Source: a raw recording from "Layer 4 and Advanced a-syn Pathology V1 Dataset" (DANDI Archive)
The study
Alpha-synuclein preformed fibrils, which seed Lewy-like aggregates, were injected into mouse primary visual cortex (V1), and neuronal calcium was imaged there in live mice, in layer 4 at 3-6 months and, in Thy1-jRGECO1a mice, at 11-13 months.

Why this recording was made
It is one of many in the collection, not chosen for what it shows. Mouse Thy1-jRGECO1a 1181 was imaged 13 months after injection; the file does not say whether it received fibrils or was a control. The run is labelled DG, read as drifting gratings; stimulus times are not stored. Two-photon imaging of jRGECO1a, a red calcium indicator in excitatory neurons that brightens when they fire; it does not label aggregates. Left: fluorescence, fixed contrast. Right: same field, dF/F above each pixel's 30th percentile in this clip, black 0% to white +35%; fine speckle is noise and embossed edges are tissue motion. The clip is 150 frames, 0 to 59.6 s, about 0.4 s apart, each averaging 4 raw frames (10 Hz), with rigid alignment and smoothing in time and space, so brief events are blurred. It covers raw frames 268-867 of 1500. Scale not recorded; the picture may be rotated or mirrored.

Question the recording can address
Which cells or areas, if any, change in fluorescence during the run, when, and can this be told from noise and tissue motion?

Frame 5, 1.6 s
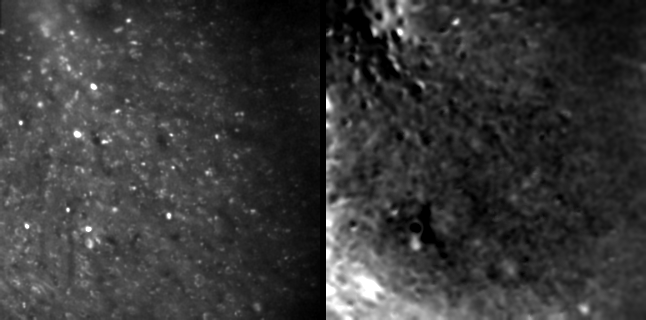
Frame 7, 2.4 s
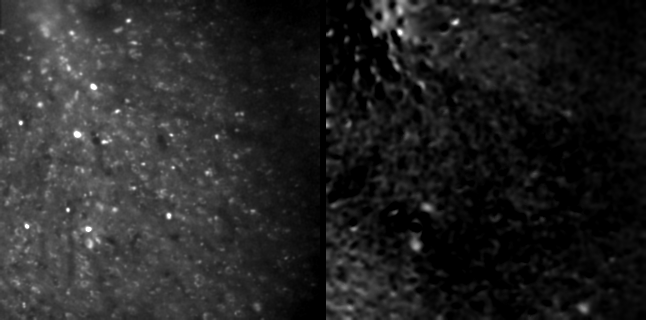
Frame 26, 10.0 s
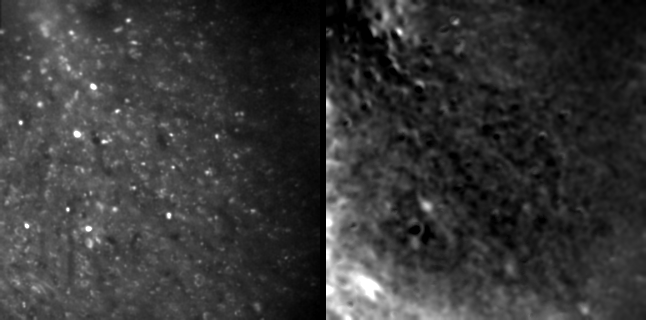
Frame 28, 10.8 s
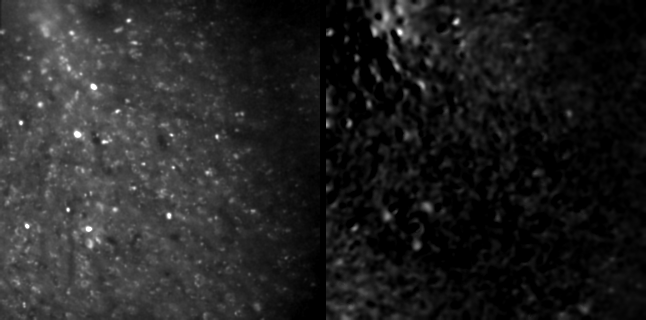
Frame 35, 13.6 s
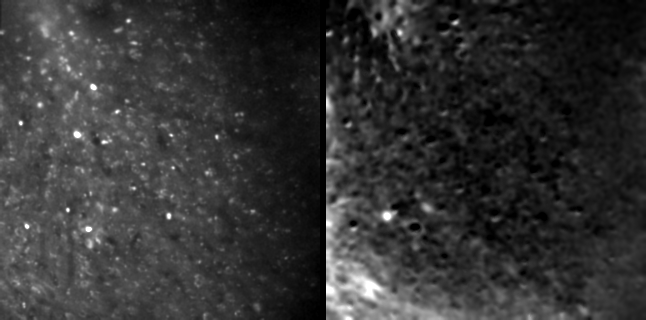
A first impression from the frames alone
Compact calcium-like events cluster around one stable punctum and occur largely one after another. Frames: the largest compact signals in the field all lie within a few profile widths of one bright punctum. They appear largely in turn: upper right (about 2-14 s), left (about 10.4-20 s), a short-armed halo (about 17 s), farther up and left (22 s, 32-34 s), right flank (24.8, 29.6, 38 s), close upper left (40.4-40.8 s) and left again (55.6 s). Raw fluorescence shows small bright lobes beside the punctum, like a loose rosette. Established: neurites close to some protein deposits can be swollen and have abnormal calcium; sensor also accumulates in lysosomes as stable puncta. Inference: the punctum may mark a stressed soma, or a deposit ringed by unusually active neurites. Defocus of a very bright object can also make false halos, but that alone poorly explains separate off-centre sites that rise and fall at different times.

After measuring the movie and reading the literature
A calcium hotspot surrounds one stable bright spot
In a mostly quiet patch of mouse visual cortex, 10 of the 14 local calcium flashes detected in one minute, including two lasting about eight seconds, came from six places around a single steady bright spot, while none was found near six other large bright spots in the same view.

Tests that cannot be run come first: nothing here labels aggregates, tells us whether the mouse received fibrils, or shows this place a second time. The cause is therefore untested. Strict turn-taking came out unsupported (P=0.16), and no process joining the sites to the bright spot was measurable.

What is seen is a focal patch of activity. Of 14 local calcium events detected at the middle threshold, 10 fall within 35 px of one steady bright spot, in 5.4% of the usable area, and none near six other large spots. The share changes with the method: 16 of 30 at a lower threshold, 10 of 16 with a slightly different correction, where one event falls near another spot, 6 of 10 as distinct sites, and 7 of 7 with the strictest correction. Enrichment holds in every version. The quiet around the other six is not blindness: 60 of 66 synthetic events placed there were recovered, though only 17 of 22 faint brief ones.

The events differ from one another. A patch at upper right peaks at 4.8 s and one at left at 13.2 s, with half-widths near 8 s; an elongated patch on the right flank flickers at about 17, 25, 30 and 38 s; a branched patch flashes at 40.4 s. A half-decay of 110-180 ms is published for these mouse lines, so the long ones imply sustained or repeated activation (inference). They do not travel. The right lower and lower lobes in the first description are mostly drift.

Could the processing have made it? Averaging and smoothing broaden brief events to roughly a second but cannot make 8-s events or place them at one spot. The 30th-percentile baseline can turn slow drift into apparent rises, as in the two lobes. Showing 60 of 150 s in one plane could exaggerate how concentrated the activity is; the unseen raw frames were not available.

What the spot means cannot be told. The sensor collects in lysosomes in these mice, and one cluster would lie this near a bright spot by chance 3-7% of the time, judged after the fact. The nearest paper opened, PMC8643497, reports hyperreactive cortex after fibril seeding, as a population effect. PMC11291145 and PMC5114608 give analogies, while PMC9718858 found no plaque-distance effect in excitatory neurons. None of five other movies showed enrichment. What is left as new is one unexplained hotspot. I favour one or a few unusually active neurons beside a sensor-filled body (about 0.6), then an ordinary active cluster (0.25).

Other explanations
1. Ordinary clustered or sparsely active neurons or dendrites that happen to include a lysosomal punctum: about 0.25. For: 14 puncta here, lysosomal accumulation known, one field, one minute, other six puncta quiet. Against: mostly quiet remainder, two prolonged events.

2. Deposit (alpha-synuclein) ringed by overactive neurites: about 0.06. For: study context; aggregate-bearing neurons are hyperexcitable in slices. Against: no aggregate label, treatment unknown, 6 of 7 big puncta lack such events, seeded cortical pathology described as intracellular.

3. Calcium events in branches of a glial cell: about 0.04. For: slow, compartmental, arranged around a centre. Against: Thy1 sensor is neuronal.

4. Motion, defocus or halo of a saturated object as the whole cause: about 0.05. For: explains crescents on the punctum and the two drifting lobes, and shift plus remote components account for 72-78% of the C and F traces. Against: 7 of 7 events left after that correction are still here; other puncta show no such rings.

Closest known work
Nearest: PMC8643497 (opened, passages). Two-photon imaging in awake mice 9 months after striatal fibril seeding; increased cortical activity, Lewy-neurite-like intracellular aggregates. Same: seeded synucleinopathy, cortical calcium. Differs: population effect in S1 with GCaMP6s; no focal hotspot around a punctum in the passages read. What is left as new: one unexplained focal hotspot beside a sensor punctum in one movie, in a mouse whose injection status is unknown.

PMC11291145 (opened, passages): slice recordings, aggregate-bearing M2 neurons more excitable than aggregate-free ones. Differs: patch clamp, labelled aggregates.

PMC5114608 (opened, passages): greatest spontaneous glutamate fluctuations within 20 um of amyloid plaques; cites neuronal and glial calcium hyperactivity near plaques (Busche 2008; Kuchibhotla 2008, 2009, not opened). Same: focal abnormal spontaneous signal. Differs: labelled amyloid, APPPS1 mice, glutamate; fewer cells there responded to stimuli near plaques.

PMC9718858 (opened, passages): SOM interneurons more active within 60 um of plaques, excitatory neurons not, which speaks against a simple analogy for this excitatory-neuron sensor.

PMC6181368 (opened, passages): jRGECO1a accumulates in lysosomes in Thy1 lines; half-decay 110-180 ms. Explains stable puncta without pathology.

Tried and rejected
- Motion or focus as the whole cause: accounts for two lobes, not for the cluster.
- Detector blind near other puncta: injected events recovered 60 of 66.
- Repeats at one site creating the clustering: still 6 of 10 distinct sites.
- Halo of any saturated object: other six quiet.
- A moving bright body: centroids fixed.
- Radial thread linking site and punctum: not found.
- Strict turn-taking: P=0.16.
- Same field in another run: none found at fixed scale; scale search failed its own positive control.
- A pair of puncta in other3: embossed motion edges, not comparable events.
- Field-wide flashes every few seconds, brightest at lower left, are common-mode and were regressed out; source not determined.

